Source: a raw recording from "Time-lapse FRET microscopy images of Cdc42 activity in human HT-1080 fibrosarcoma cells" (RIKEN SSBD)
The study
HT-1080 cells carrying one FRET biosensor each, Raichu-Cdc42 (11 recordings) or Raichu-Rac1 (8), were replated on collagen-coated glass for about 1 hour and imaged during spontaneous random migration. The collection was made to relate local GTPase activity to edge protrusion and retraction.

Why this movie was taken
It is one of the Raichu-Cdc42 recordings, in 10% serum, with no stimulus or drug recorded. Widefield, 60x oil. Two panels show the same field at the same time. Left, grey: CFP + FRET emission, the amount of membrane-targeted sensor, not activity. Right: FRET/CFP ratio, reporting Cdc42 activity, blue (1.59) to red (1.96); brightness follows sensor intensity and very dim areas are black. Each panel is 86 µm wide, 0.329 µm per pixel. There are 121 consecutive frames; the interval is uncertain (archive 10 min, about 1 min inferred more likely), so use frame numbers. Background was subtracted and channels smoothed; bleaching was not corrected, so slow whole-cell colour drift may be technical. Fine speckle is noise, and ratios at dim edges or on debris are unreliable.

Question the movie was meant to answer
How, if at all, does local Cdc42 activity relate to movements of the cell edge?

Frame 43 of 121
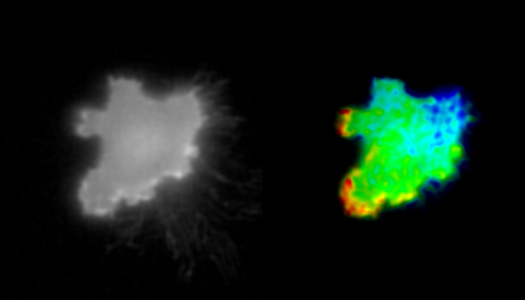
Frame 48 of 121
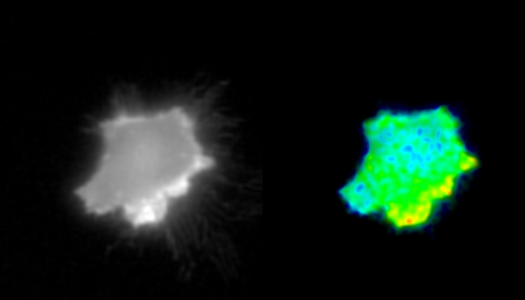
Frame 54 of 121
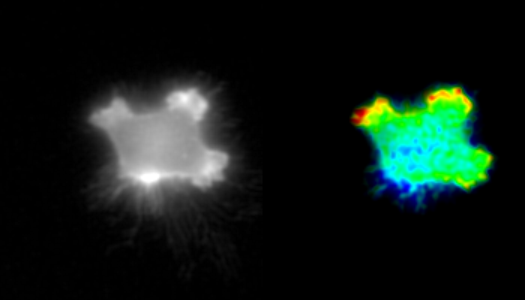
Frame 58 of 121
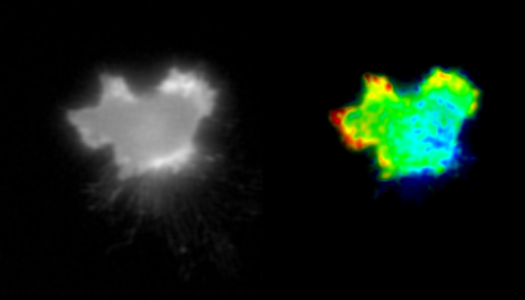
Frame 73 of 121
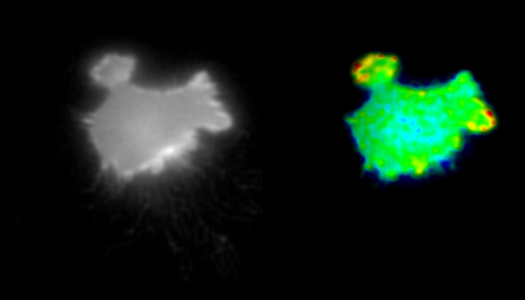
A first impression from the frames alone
The active zone often passes to the neighbouring sector in one rotational direction, like a wave travelling round the edge. Seen: during 42-55 activity moves from the knob and corner lobe, along the former fibre-bearing rear, to the side lobe, and then to the lobes beyond it. During 55-66 it moves from the winning corner to the adjacent end of the rear, with the opposite end of that rear active by 66. During 89-100 it moves from the regrown knob to the neighbouring fibre-bearing corner and along the rim. During 110-117 it moves from the fingers to the corner, along the rear rim, and to its far end. All these sequences run in the same sense (counterclockwise as displayed). There are exceptions: around 73-78 the front jumps across the cell, and at 97-103 the spike and bumps run the other way. Established: lateral protrusion waves occur in other spreading and migrating cells. Inference: an excitable Cdc42/actin wave with a refractory wake could bias direction within a single cell.

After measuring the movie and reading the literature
Active edge circles the cell, without fixed handedness
In this crawling cancer cell the zone of edge growth and Cdc42 activity swept about twice round the rim in one direction and then went both ways, and other cells circled the opposite way or both ways, so no lasting direction is shown.

A cell crawling at random must keep choosing a new front. The first reader proposed that here the choice passes to the neighbouring sector in one rotational sense, as a wave. The test that claim needs is an excess of one sense over chance, and it is not met. I counted three counterclockwise and three clockwise sweeps in the edge map, the counterclockwise ones longer. Direction-symmetric surrogates match the overall index 15-18% of the time, and over frames 42-121 the index is 0.10 or less. The tests have low power, so a weak bias is unproved, not excluded.

One episode is real. From about frame 37 to 73 the front travels counterclockwise through about 1.9 turns, in the Cdc42 ratio and in edge gain and loss measured from the other panel. The cell body does not turn with it. Around frames 49 and 65-67 several lobes are active at once, so this is partly hand-over between neighbours. Afterwards the front jumps across the cell, reverses clockwise by 150-180° around 77-86, and sweeps both ways. The turn near frames 100-105 changes sign with preprocessing in the ratio map, because the angle is poorly defined when the signal is weak; exact turn counts are approximate.

Full-turn runs in both maps occur in three of the four cells opened. Cell03's are clockwise, cell01 goes both ways, and cell10 has none in its edge map. There is no common handedness. Direction carries over between blocks of 6 to 12 frames but not of 18 (10 of 20 pairs), close to one circuit. Memory from circuit to circuit is therefore not shown.

Cause is untested. Edge movement precedes the Cdc42 ratio in all four cells, by about half to one frame, so activity follows the protrusion and nothing here shows it drives the wave. A refractory wake and an ordinary protrusion-retraction cycle in a cell of limited area fit equally.

The probable source paper, PMC4669460, already reports laterally propagating, wave-like protrusion in randomly migrating HT-1080 cells, and protrusion before activation. It imposes a left-right symmetric response, and the passages I read do not treat handedness. Rotating pseudopodia are also described in Dictyostelium (PMC2581918). What remains is a clear example of a known behaviour. Whether direction outlasts a circuit needs all 19 recordings and a shuffle of whole sweeps within each cell.

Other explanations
1. Chance direction in a symmetric process: surrogates give such runs about 40% of the time; persistence at 18 frames is 10/20. Favoured for the net CCW sense, about 65%; it does not deny that bands travel.
2. Independent lobes switching at fixed sites. For: 15 of 20 ratio patches drift 5°/frame or less; several lobes coexist. Against: the five drifting ratio patches are all CCW (6-11°/frame), and edge bands slant. About 25% as the whole account.
3. True chiral bias of HT-1080 cells. Against: cell03 CW, cell01 both ways. Under 5%; four cells cannot exclude a weak one.
4. Whole-cell rotation. Against: 17° or less net in cell04. Under 2%.
5. Artefact. Unwrapping the angle through low-amplitude frames can create or flip turns (frames 100-105 do so), so turn counts are approximate. The bands themselves appear in the left-panel edge map as well. About 5% for the 37-73 bout.
6. Excitable Cdc42 wave with refractory wake as driver. Compatible, unproved; ratio lags the edge. About 10%.

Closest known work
PMC4669460 (opened): probably the same dataset; lateral wave-like protrusion and Cdc42 response in randomly migrating HT-1080. Left as new: only the per-cell sense and its reversals, which I did not find there.
PMC2581918 (opened, passages): Dictyostelium 'rotation' (lateral propagation of pseudopodia), oscillation, elongation and transitional patterns. Same class of behaviour; different species, no Cdc42 sensor.
PMC2573959 (opened, passages): HT-1080 edge tracking with Rac1; no rotating wave in the passages searched.
PMC3305346 (abstract only): curvature waves in Dictyostelium, usually along alternating sides.
PMC7380942 (abstract only): propagating RhoA/Rac1 waves in migrating cells.

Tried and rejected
Patch slopes and patch-to-patch counts: no stable bias; the latter also links unrelated patches. Cell03 counts flip with threshold (0 CCW/8 CW, then 1/2; edge 4/3). Longest-run scan: cannot discriminate, since planting a wave hardly changes it. Combined p-values: not used, since cell10's index and rotation disagree in sign and I chose the band. Cell10's index reaches p=0.036 and 0.049 for CW while its edge rotation is +1.16 turns. Whole-body rotation rejected. Correction: my first draft called cell01 directionless; it circles both ways. Cdc42_cell02 unavailable.

